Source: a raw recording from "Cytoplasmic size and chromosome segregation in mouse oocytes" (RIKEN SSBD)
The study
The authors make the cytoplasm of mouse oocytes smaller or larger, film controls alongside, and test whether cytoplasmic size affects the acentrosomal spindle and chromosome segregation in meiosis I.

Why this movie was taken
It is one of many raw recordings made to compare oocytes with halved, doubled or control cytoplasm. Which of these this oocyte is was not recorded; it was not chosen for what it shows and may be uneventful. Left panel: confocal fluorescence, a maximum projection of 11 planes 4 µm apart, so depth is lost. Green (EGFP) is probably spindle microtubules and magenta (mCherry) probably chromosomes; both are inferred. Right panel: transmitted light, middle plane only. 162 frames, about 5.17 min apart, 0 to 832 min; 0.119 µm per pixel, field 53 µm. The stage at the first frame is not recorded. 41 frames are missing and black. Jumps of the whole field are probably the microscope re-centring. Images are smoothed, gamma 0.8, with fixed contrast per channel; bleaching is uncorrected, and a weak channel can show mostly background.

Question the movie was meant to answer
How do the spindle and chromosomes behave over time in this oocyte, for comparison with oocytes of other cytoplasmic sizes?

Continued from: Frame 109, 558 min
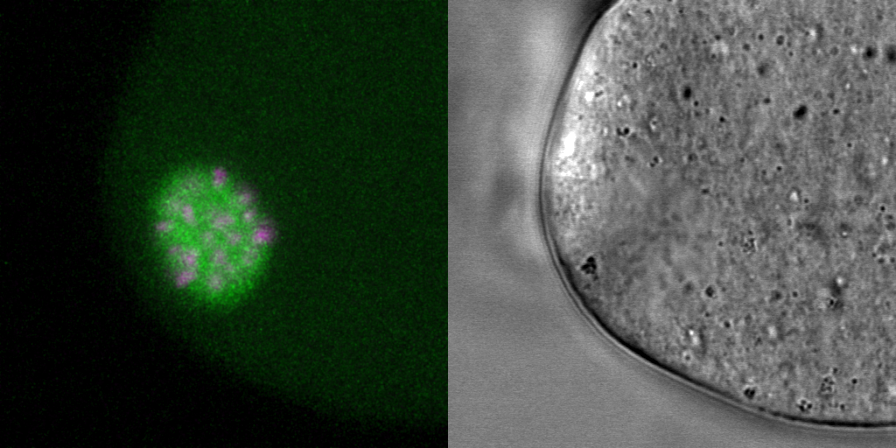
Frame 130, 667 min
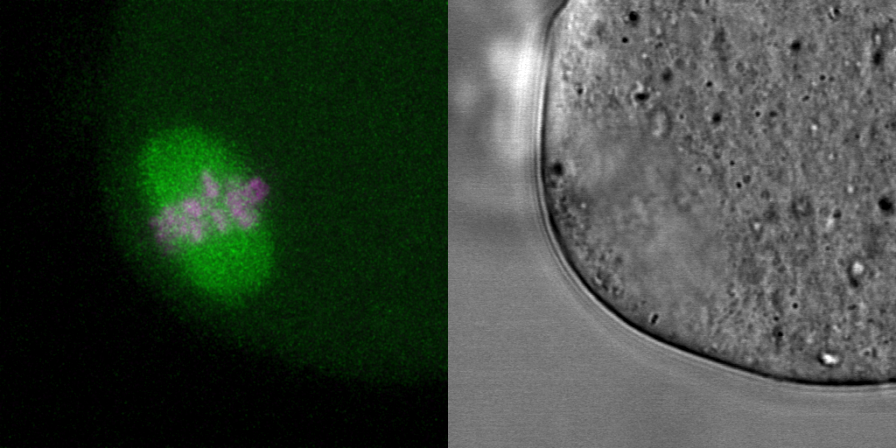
The oocyte has made its meiosis II spindle bipolar and brought its chromosomes into a plate, reaching late prometaphase or metaphase II. Most elongation occurs by 579 min, when the microtubule mass stretches from about 17 to 21–22 µm with a clear axis; it gains little afterwards. The balance suggested at 558 min was therefore premature, unless oblique viewing had hidden the axis; changed organelle positions and cortical outline allow some rolling. Antiparallel sliding by kinesin-5 is a probable driver.

Congression is slower. The chromosomes, probably dyads, narrow from a loose band about 8 µm deep at 579–594 min to a ragged one about 6 µm deep by 667 min, probably through motors and attachment correction. The barrel keeps broad ends.

The spindle lies roughly parallel to the cortex, about 5 µm away, as is usual in mouse eggs. No chromatid separation is visible; in other work, Emi2 holds APC/C inactive at metaphase II until fertilisation. Arrest cannot yet be confirmed.

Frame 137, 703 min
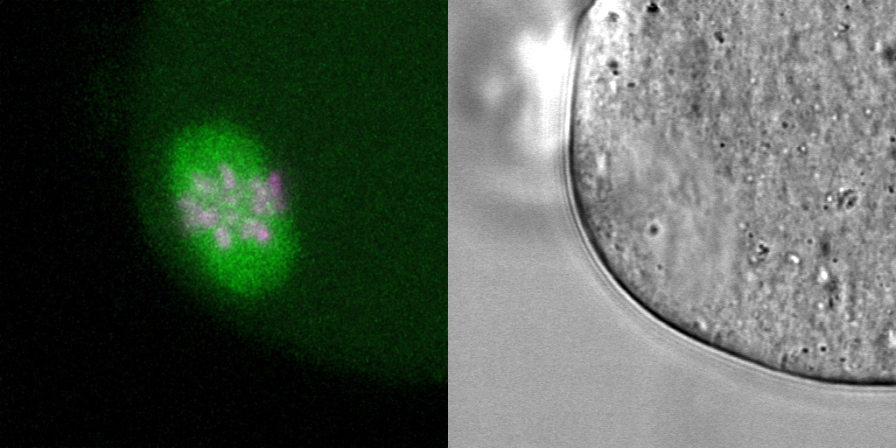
The oocyte is holding its meiosis II spindle and is probably tipping it, turning the edge-on plate into an oblique view. The chromosomes still form a band about 6 µm deep at 672 min, then open out by 698–703 min into a ring of separate bodies, roughly 13 by 9 µm, around a microtubule-rich centre. Mouse metaphase plates seen toward the pole often look like this, with chromosomes arranged around a central microtubule bundle.

The spindle stays about 21–22 µm long and 5 µm from the cortex. A tilt of some 25–30° would open the plate this far while shortening the projection by only 1–2 µm, and changing organelle positions allow rolling of the oocyte. Real loss of alignment remains possible, because depth is lost.

Anaphase II is unlikely: an apparent gap at 698 min does not become two separating sets. The oocyte therefore remains in late prometaphase or metaphase II, consistent with, but not proof of, arrest.

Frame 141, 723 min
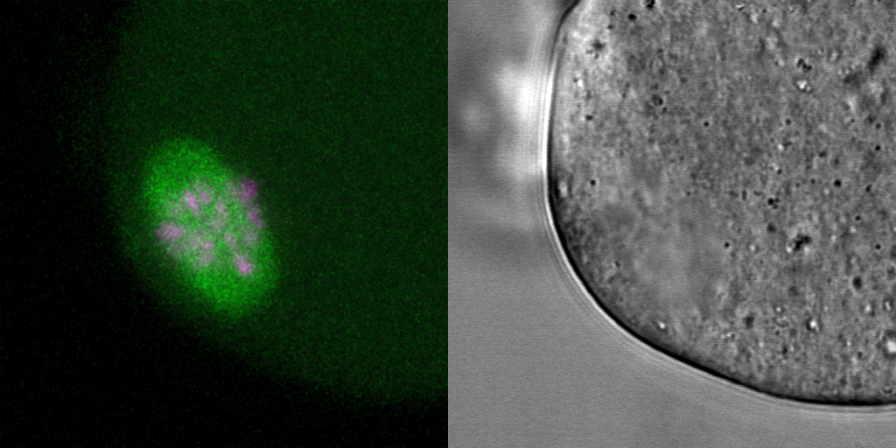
The oocyte is keeping its meiosis II spindle intact while the chromosomes rearrange across its middle, with no sign of anaphase II. The separate bodies still form a ring at 708 min. By 713 min some lie nearer its centre, and by 723 min they are scattered across an area about 13 µm wide and 10 µm or slightly more along the axis, several at the spindle edge farther from the cortex.

The microtubule mass stays about 22 µm long and 13 µm wide, still some 5 µm from the cortex. Further tilt or rolling could rearrange the projection without much shortening it, and organelle positions keep changing. Individual chromosomes may also be shifting as motors and microtubules push and pull them, with some real loosening of the plate. Because the ring was so brief, the 703 min comparison with a pole-on plate was weak evidence for intact alignment.

The chromosomes do not divide into two sets, so this remains late prometaphase or metaphase II, with arrest still unproven.

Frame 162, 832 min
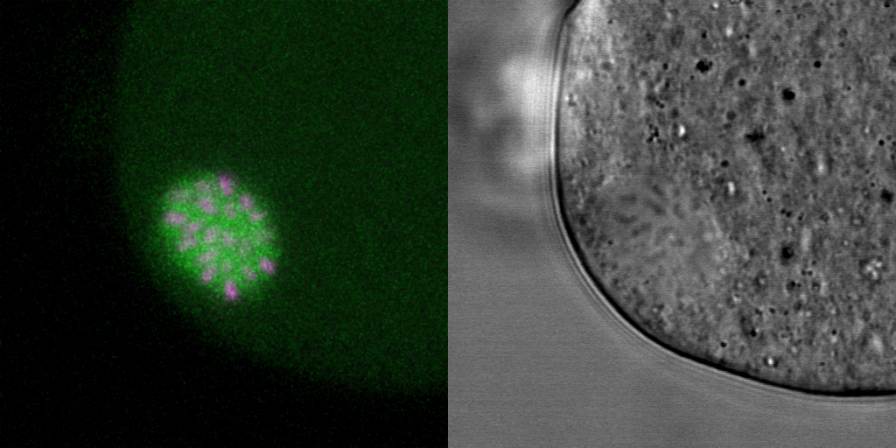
The oocyte is keeping its meiosis II chromosomes together while the spindle probably swings until it is viewed nearly pole-on. The microtubule mass appears to shorten gradually, from about 22 µm at 729 min to 20 µm at 760 min and 16 µm by 807 min, then holds near 15–16 µm to 832 min, while its width stays near 13–14 µm. Meanwhile the chromosomes open into an evenly spaced disc of about 20 separate bodies, matching the 20 dyads expected in mouse.

True spindle shortening with scattered chromosomes could give a similar projection. However, many chromosomes are now resolved together in the single transmitted-light plane, which favours a plate lying nearly flat in it. The loosening considered at 723 min was therefore probably mostly tilt. The mass stays about 5 µm from the cortex, so turning along the cortex or rolling of the oocyte is likely.

No separating chromatid sets appear. Nearly three hours with a plate and no anaphase II fits metaphase II arrest, probably maintained by Emi2, but segregation accuracy in meiosis I remains unproven.

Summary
A mouse oocyte divides without centrioles: organising centres and chromatin-driven nucleation are thought to build microtubules, which motors then sort into a spindle. Here the nuclear envelope broke down at 21–26 min. A microtubule mass formed by 72 min and elongated by 83 min, but bivalents wandered for hours, with one beyond the spindle at 202 min and recaptured by 217 min. The spindle centre slowly came from about 20 to 14 µm from the nearest cortex between 171 and 398 min, when the bivalents still formed only a broad band. By 424 min anaphase I was under way, with smaller, more numerous bodies spread along a lengthened spindle close to the cortex; five minutes later the sets were 22–24 µm apart and a polar body was budding. They reached about 30 µm apart by 445 min, a probable laggard merging with the polar-body set, while the furrow narrowed around the midzone and the polar body changed shape repeatedly. From 506 min a second microtubule ball grew around the retained chromosomes, became bipolar by 579 min, and gathered them into a ragged plate by 667 min. Without anaphase II by 832 min, metaphase II arrest is likely; the final scattered-looking disc is probably a plate seen nearly pole-on.

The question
Partly. The movie shows breakdown, spindle assembly and elongation (26–93 min), long prometaphase I (129–398 min), division (424–496 min) and meiosis II assembly (506–667 min). Anaphase I began between 398 and 424 min, roughly 6.2–6.7 h after breakdown. No tight meiosis I plate was seen, but tilt and the missing frames at 403–419 min could hide one. A probable laggard at 429 min joined the polar-body set by 444 min. About 20 bodies at 832 min fit a normal count, but overlap in projection means aneuploidy or separated chromatids cannot be excluded. The oocyte's size class is unknown, and the visible arc of cortex fits circles from about 54 to 74 µm as its shape changes, too variable to assign one, so the movie alone cannot show any effect of cytoplasmic size.

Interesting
First, the spindle reached about 24–25 by 20 µm in meiosis I but 21–22 by 13–14 µm in meiosis II, although the oocyte had lost only a polar body. Chromatin amount, or cell-cycle regulators, may set width alongside cytoplasmic volume. Confidence is moderate, given tilt. Three-dimensional measurements after removing chromosomes at constant volume would test this.

Second, polar-body chromosomes opened into an arc or ring around diffuse microtubules (512–532 min) as the oocyte's set built its new ball. Another oocyte of this set also keeps microtubules around its spread polar-body chromosomes. Shared cytoplasm might synchronise them, or these could be leftover microtubules seen obliquely. Confidence is low. Severing the bridge by laser and imaging growing plus ends with EB3 would distinguish these.

Third, the cortex did not bulge at 424 min, yet a bud stood out by 429 min, and the polar body was large, up to 18 by 27 µm, with lobes that came and went within minutes (450–501 min). In other mouse oocytes an actin-driven push after anaphase onset forms the protrusion [PMC6168559], and spindles that accelerate too little at this step give larger polar bodies [PMC7341875]. A weak late push and a weakly anchored cortex could explain this one. Confidence is moderate for the shape change, low for the cause. Imaging actin, myosin and full volumes every minute through anaphase would test it.

